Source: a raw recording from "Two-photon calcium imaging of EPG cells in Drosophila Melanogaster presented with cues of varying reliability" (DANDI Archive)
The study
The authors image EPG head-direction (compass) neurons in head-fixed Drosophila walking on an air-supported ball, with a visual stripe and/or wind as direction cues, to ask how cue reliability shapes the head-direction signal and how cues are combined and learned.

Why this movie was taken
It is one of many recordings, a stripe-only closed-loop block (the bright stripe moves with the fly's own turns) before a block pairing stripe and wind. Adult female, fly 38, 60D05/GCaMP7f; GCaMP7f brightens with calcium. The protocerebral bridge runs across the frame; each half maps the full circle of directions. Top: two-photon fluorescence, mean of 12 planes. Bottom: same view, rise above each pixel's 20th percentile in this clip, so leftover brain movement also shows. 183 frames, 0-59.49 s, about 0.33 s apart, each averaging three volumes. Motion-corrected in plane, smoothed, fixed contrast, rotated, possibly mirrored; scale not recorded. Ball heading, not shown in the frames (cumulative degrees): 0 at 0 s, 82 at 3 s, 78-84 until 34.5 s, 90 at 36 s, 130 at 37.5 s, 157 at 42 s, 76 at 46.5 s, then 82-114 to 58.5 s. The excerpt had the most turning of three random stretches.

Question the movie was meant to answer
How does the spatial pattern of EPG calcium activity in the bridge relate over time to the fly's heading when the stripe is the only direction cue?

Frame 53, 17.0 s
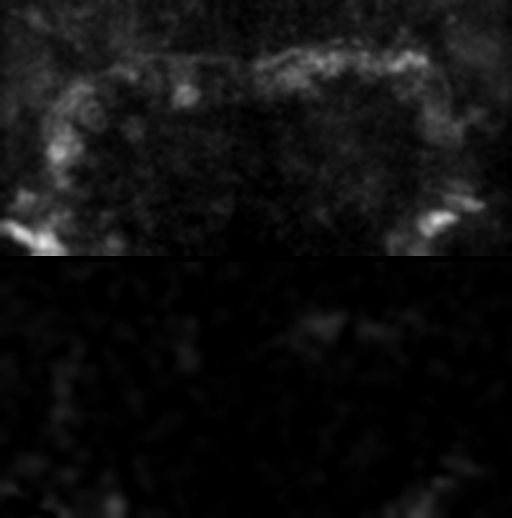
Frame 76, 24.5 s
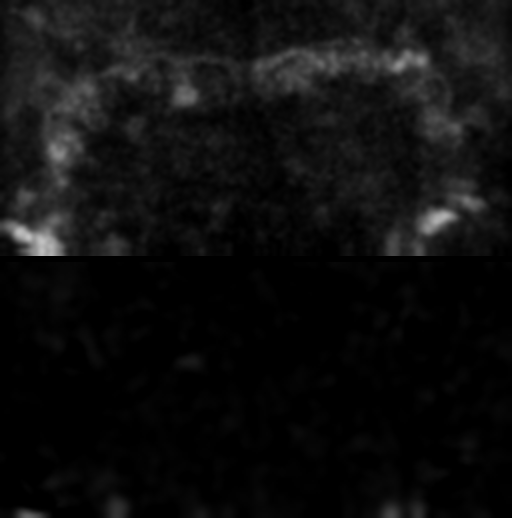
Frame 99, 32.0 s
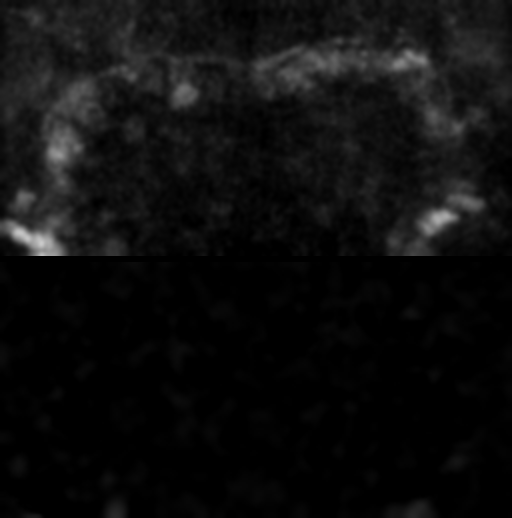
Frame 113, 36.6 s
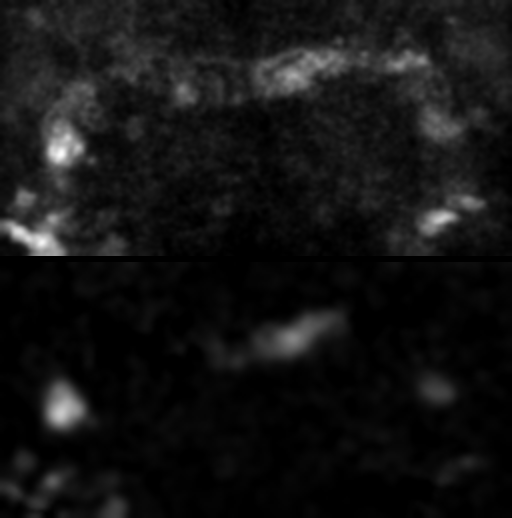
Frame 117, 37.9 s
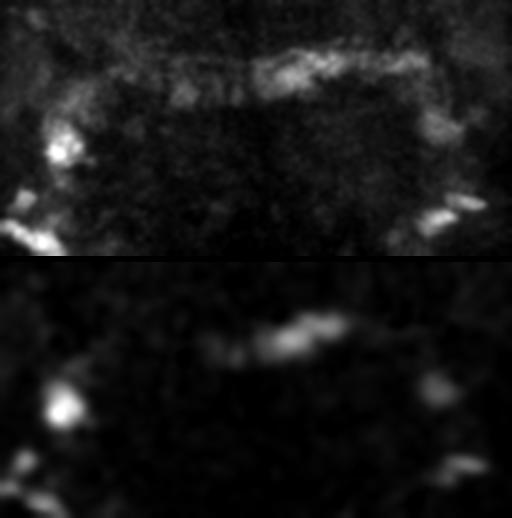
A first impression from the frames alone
Faint flickers in the silence seem to recur at the angle where the bump later returns. Seen: with the ring apparently silent, barely visible islands recur in the medial patch (about 15.0, 17.0, 21.9, 28.8, 34.0 and 35.6 s). At 15.0, 17.0, 21.9 and 35.6 s there is a trace in the opposite half's lateral glomerulus. That pair forms one angle on the two-copy map and is close to where the strong bump reappears at 36.6 s. The last readable weak bump, at 7-12 s, sat elsewhere. Inference: the network may keep a near-threshold trace of the stripe-anchored angle, so the silence would be low gain rather than a lost heading. The signals are close to noise, and other faint spots also occur (one near the middle of the left half at 11.8-15.0 s, a more lateral one at 27.1 s), so this is a lead only.

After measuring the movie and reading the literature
A faint compass bump during apparent silence
While one fly stood still and its compass neurons looked silent, very weak activity still matched between the two halves of the map, but it was mostly not at the later return direction until about three seconds before the fly's logged heading changed.

The main claim, that flickers in the silence recur at the return angle, did not pass its test. Between 12.7 and 32 s only 7 of 19 agreed weak frames lay within 45 deg of that angle (5 of 23, 6 of 17 and 5 of 13 with other baselines), where a bump fixed there plus noise would give at least 92%. Tests that cannot be run here are a calcium-insensitive channel, raw planes, leg movement, and removal of the stripe.

What is seen is a matched residue. The bridge holds two copies of the compass, so real activity must appear at corresponding places in both. In this one silence it did: the left-right pattern matched the active map (r=0.73), survived removal of residual shift and background, and reversed when one half was rotated by half a circle. Paths displaced off the bridge gave nothing. Similar coupling occurred in 4 of 7 still epochs across 2 of 3 movies with long stillness; it was absent in rec_15981951, where a steady weak bump may simply fluctuate too little.

Position is less certain. Heading 81 deg predicts ring position 0.9-1.0. Early weak frames lay mostly at 6-7.6, near the fading bump, with brief visits near 1; the 15.0 s event belongs to the first group. Slow decay of the old bump and the choice of baseline explain part of this. From 32.7 s, 11 of 11 passing frames (of 13) sit at the expected angle with under a third of the later strength, before the logged heading moves. This precedes the turn, not necessarily movement. In the same fly's other deep silence the position changes with the baseline, from 1 of 10 to 11 of 11 frames at the return angle, so it neither repeats nor refutes the claim.

Averaging 12 planes and three volumes, and choosing a stretch with much turning, would not create matching between distant halves, though they limit sensitivity and hide focus changes. Flicker strength also correlated modestly with bottom-edge changes (0.34, -0.32) and cell bodies (up to 0.28), so movement or arousal may contribute.

My reading, an inference, is a ring at low gain whose faint bump is unsteady, and which the still-visible stripe re-anchors. Stored memory is unnecessary but not excluded. Dim bumps at low turning speed are known (PMC9729112), and the source says the bump is stable in still flies while excluding immobile or poorly fitted times from main measures. The position of the residue in near-silence was not found in print. With one fly, it is a modest lead.

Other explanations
1) Held memory of the stripe-anchored angle. Against: only 7 of 19 agreed frames within 45 deg (5 of 23 to 5 of 13 with other baselines) where a fixed bump predicts at least 92%. For: 11 of 11 ramp frames; in the same fly's other silence one baseline of four gives 11 of 11 at the return angle. A memory in voltage below calcium threshold cannot be tested. About 0.12.
2) Pure noise: against coupling controls and 19 of 52 frames passing at a 1% false rate. It still explains single spots such as 27.1 s (halves disagree at 2.7 and 4.3). About 0.03.
3) Brain motion or focus: in-plane shift SD 0.05-0.09 px; but flicker strength does correlate with bottom-edge frame differences (0.34 and -0.32) and cell-body ROIs (0.28, 0.22), and z motion is not measurable. About 0.07.
4) Slow decay of the old bump plus baseline choice: explains much of the position near 7 at 12-14 s; high-pass removes that run, but events at 7.0 (15.0, 22.2-22.5 s) and 6.1 (20.6 s) remain. About 0.13.

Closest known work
Nearest opened: PMC9729112 (passages): EPG bump amplitude rises with rotational speed, so a dim bump in a still fly is expected. Left as new: where the residual activity lies on the ring during near-silence.
PMC12321575 (passages): same dataset; stable bump when still; immobile and poorly fitted times excluded.
PMC5306390 (passages): bridge model in which the bump vanishes for tens of ms and can be 'stored' in sub-threshold potentials, also spontaneous shifts in darkness; differs as a model and in time scale.
PMC5440168 (passages): EPG bump amplitude varies with angular velocity; no silent-period analysis found.
PMC10881393 (passages): excludes standing times from phase analyses.
PMC11584021 (passages): EPG and sleep, no bump position.
PMC10168698 (not opened, abstract): brain-wide activity tied to walking.
Seelig and Jayaraman 2015: not found openly; known only as cited in PMC5306390.

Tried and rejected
Rejected after checking: my first reading that the same fly's other silence put the trace opposite the return angle; it holds with a local baseline or high-pass, and vanishes with the clip's 10th-percentile baseline. Dimming of the left half at 18.0-18.7 s excluded. No repeated frames. Steady trace relative to the bump-away level: unreadable, because return-angle ROIs were never bump-free in active frames. ROI z-scores: the high-pass window removed the 33-36 s ramp. Time-shift coupling at 32-36 s: uninformative, the bump is steady. Coupling absent in rec_15981951 (1.4 and -1.1 SD) although a weak bump is visible, and 1.1 SD in rec_15981975 at 0-5 s: steady bumps give little fluctuation, so this test can miss a real bump. rec_15982003 and rec_15981984: too little stillness. Searches gave nothing closer.

